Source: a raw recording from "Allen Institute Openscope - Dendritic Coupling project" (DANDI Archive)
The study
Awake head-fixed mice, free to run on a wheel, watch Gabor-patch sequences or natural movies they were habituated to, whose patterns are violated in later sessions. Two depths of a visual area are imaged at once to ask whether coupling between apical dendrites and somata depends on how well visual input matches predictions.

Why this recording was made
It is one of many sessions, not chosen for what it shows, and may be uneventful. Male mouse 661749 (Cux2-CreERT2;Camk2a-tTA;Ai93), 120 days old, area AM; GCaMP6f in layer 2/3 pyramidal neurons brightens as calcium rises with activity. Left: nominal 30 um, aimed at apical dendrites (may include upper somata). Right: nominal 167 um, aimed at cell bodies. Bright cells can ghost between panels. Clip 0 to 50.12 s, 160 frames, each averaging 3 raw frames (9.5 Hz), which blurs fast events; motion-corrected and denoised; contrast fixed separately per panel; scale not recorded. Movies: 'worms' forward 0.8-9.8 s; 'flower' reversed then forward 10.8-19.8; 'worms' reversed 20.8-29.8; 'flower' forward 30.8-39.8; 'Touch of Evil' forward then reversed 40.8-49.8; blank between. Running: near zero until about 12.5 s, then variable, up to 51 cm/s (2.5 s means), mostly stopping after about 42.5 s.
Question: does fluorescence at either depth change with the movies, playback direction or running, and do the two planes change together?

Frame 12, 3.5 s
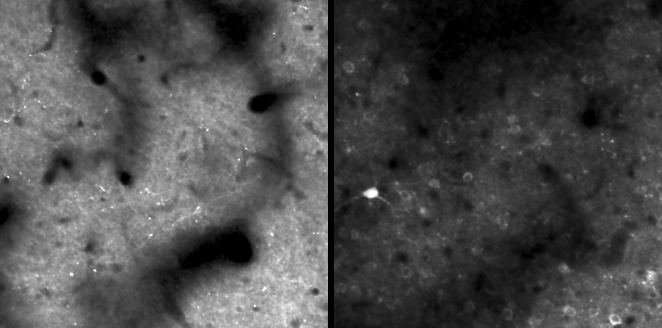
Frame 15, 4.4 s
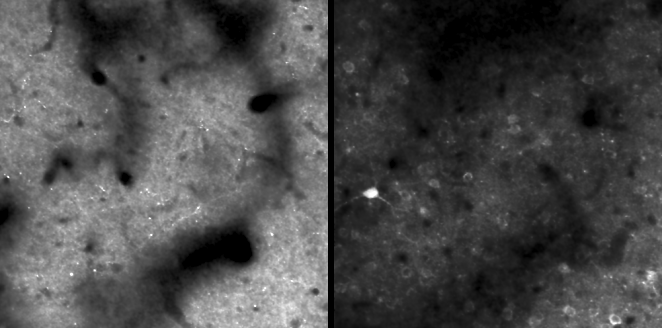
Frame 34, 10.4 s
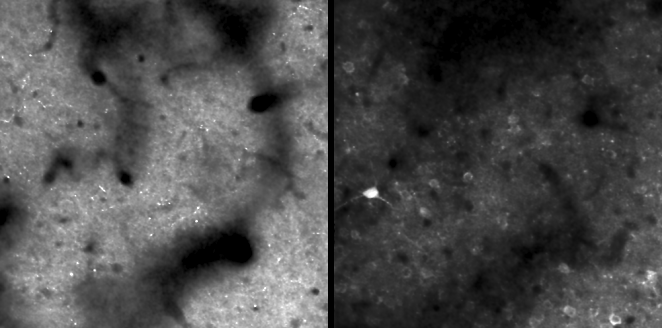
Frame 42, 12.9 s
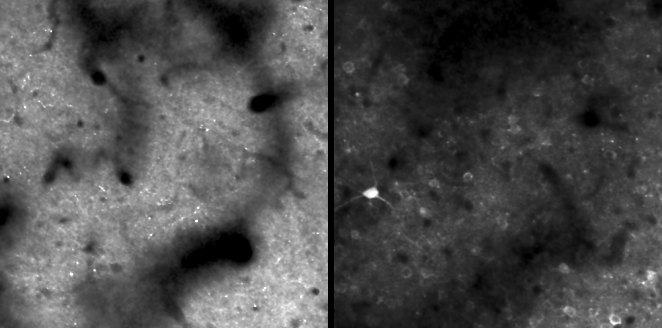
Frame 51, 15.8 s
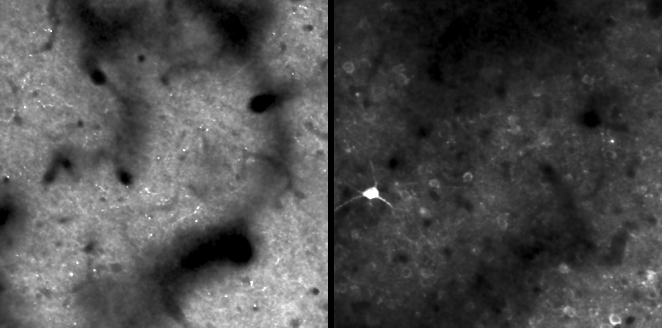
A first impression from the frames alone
Recurrent deep events cluster just after movie starts and movie midpoints, a possible 4.5 s stimulus phase. The notes treat these recurrences as unrelated to the movies, but their timing within each 9 s movie is not scattered. Measured from movie onset, the edge process peaks at about 0.8, 4.9 and 9.0 s ('worms' forward), 4.4 to 4.7 s ('worms' reversed) and 4.6 to 4.9 s ('Touch of Evil'). The vessel punctum peaks at about 4.6, 5.0, 1.0 and 0.5 s in four later movies. Folded at 4.5 s, all nine peaks fall between about -0.1 and +1.0 s. The very bright neuron's burst (peak 16.1 s, 5.3 s into its movie) and its small brightening at 41.3 s also fit. Three edge-process events are also about 20 s apart (5.7, 25.2 to 25.5, 45.4 to 45.7 s). If each 9 s presentation is two 4.5 s clips, as 'reversed then forward' suggests, these structures may respond to clip starts or direction switches across movies, at rest and while running. The fold was chosen after seeing the data. Some rises start early (24.6 s and 15.1 s precede the presumed midpoint), many boundaries have no event, and other cells (7.2, 13.9, 43.5 s) do not fit.

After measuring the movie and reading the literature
Apparent movie-timed flashes look like chance timing
Two small structures and one bright neuron in a mouse's visual cortex flashed at times that seemed tied to the starts and middles of movies, but when two of them were found again in two other sessions only 1 of 10 flashes kept that timing, so the pattern is most likely coincidence.

The tests that would settle this, the stimulus table and the whole session, could not be run. What follows rests on 50 s excerpts.

The first reader saw brief brightenings in the cell-body plane of area AM that seemed to follow a 4.5 s beat set by the movies. The flashes themselves are real: all nine listed peaks of the edge process and vessel spot are there, 16-68% above baseline, and the neuron brightened at 16.1 s. The image moves at most 0.05 px and no frames repeat. I take them for ordinary calcium transients (inference).

The beat is much weaker. Two spot events were left out of the list. One listed event is at a movie's end, and two begin before the presumed midpoint. With the omitted peaks 8 of 11 fall in the favoured window, p=0.018 before allowing for choice of structures, and periods of 4.1-4.5 s fit about equally well. Among all deep events 36% of 53 fall there against 28% by chance, p=0.13. Four other movie sessions pooled give 31.7% against 27.8%, p=0.11, and 28.5% against 26.8% without the clip ends.

The best available test is the same animal. The spot and neuron were found by image registration in two other sessions. There 1 of 10 events falls in the window, which is chance level. At the edge process's registered place 0 of 4 peaks do, though its identity there is doubtful. The neuron's events did not recur when a movie was shown twice.

Results against my reading: the edge process is 5 of 5 in this clip; the spot's events elsewhere group, but before the boundary (p=0.026), and its eleven peaks pooled give p=0.049; deep fractions lie slightly above chance in all six files, including the Gabor control; and some movie starts in other files have many onsets. All are uncorrected. Averaging three frames cannot make the grouping; picking a fold from eleven events in a short excerpt can.

I conclude, for these three structures only, that the common phase is most likely coincidence. The cause of each transient is untested: weak tuning to movie content remains possible, as sparse timed movie responses are known in AM-PM (PMC10619982) and V1 (PMC8397750). I found no source paper, and nothing new is left standing.

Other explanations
1. Weak tuning of individual structures to movie content or timing (about 13%). For: sparse, timed movie responses are known, and punctum phases group somewhat. Against: same-movie repeats in 15985198 do not match (deep correlation 0.03 and -0.06; different movies reach 0.6), but one repeat cannot exclude unreliable tuning and I had no real-data positive control for locking.
2. True response to 4.5 s starts or direction switches (about 3%). For: 15.4, 16.1 and 45.7 s are in direction-switch movies; deep onsets at the two switches here are 8 and 1 (1.4 expected), but six of the eight are branches of one neuron. Some switches elsewhere exceed expectation (15984982 shallow 12 and 9 against 7.8, though its single-direction midpoints give 17, 7, 15), and in 15984188 deep switches (5, 3, 5) exceed single-direction midpoints (0, 2) but not the 5.4 expected. Some movie starts have many onsets (15985294 shallow 16 and 39 against 5.8, then 3, 5, 5; 15985198 deep 18 against 6.9 during running). Against: 15985294 deep switches 2 and 2 against 6.4 expected; two onsets before the presumed midpoint; the out-of-sample result.
3. Running or arousal (about 1% for the phase). Neuron events in 15985198 fall at 33.1 s (about 1 cm/s), 38.8 and 41.9 s (running) and 48.2 s (still); edge events here come at rest and running.
4. Acquisition or processing (about 1%). Shift at most 0.05 px. Three-frame averaging blurs times by about 0.3 s: jittering the eleven peaks by 0.16 s leaves 6-10 of 11 in window, so it does not create the grouping. The short excerpt can: it leaves only 11 events to choose a fold from. The neuron correlates with the same place in the shallow plane (r=0.60, 0.54 after subtracting the field mean), possible crosstalk that does not affect its timing.

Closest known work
Nearest: PMC10619982 (opened, passages). AM-PM neurons average about six movie-fields each in a repeated movie, at rest or running. Same: includes AM, several response times per cell. Differs: spiking units, many repeats, no 4.5 s fold.
PMC8397750 (opened, passages): L2/3 V1, two-photon, sparse episodes precise in movie time. Differs: V1, GCaMP6s, many repeats of the same clips, no common phase across movies.
PMC7366664 (opened, passages): AM activated by coherent motion. Differs: nothing on starts or switches in what I read.
PMC10860604 and PMC10192216 (opened, passages): earlier pattern-violation data of the programme. Differs: no natural movies found.
PMC10203305 (not opened, abstract): film-cut responses in human brain.
Left as new: nothing supported; a phase shared across different movies is the only new part, and it failed the test.

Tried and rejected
Motion, repeated frames, saturation. Automatic all-event detector in both planes of six files: lowest p 0.018 (15985294 shallow), 0.090 with whole-population shifts, one of twelve tests. Free-period scan: p=0.001 for the selected nine, 0.02 for all eleven. Same-movie repeat correlation. Pooled and clip-end-trimmed tests, local registration and averaging jitter. Edge process at its registered place. Checks failed with code errors and were rerun as 20 and 30. Corrected since the first version: the edge place was called untestable, and running in 15985198 was said to start at 33 s; it is 1-2 cm/s until 37.5 s. Not available: stimulus table, raw-rate data, whole session.

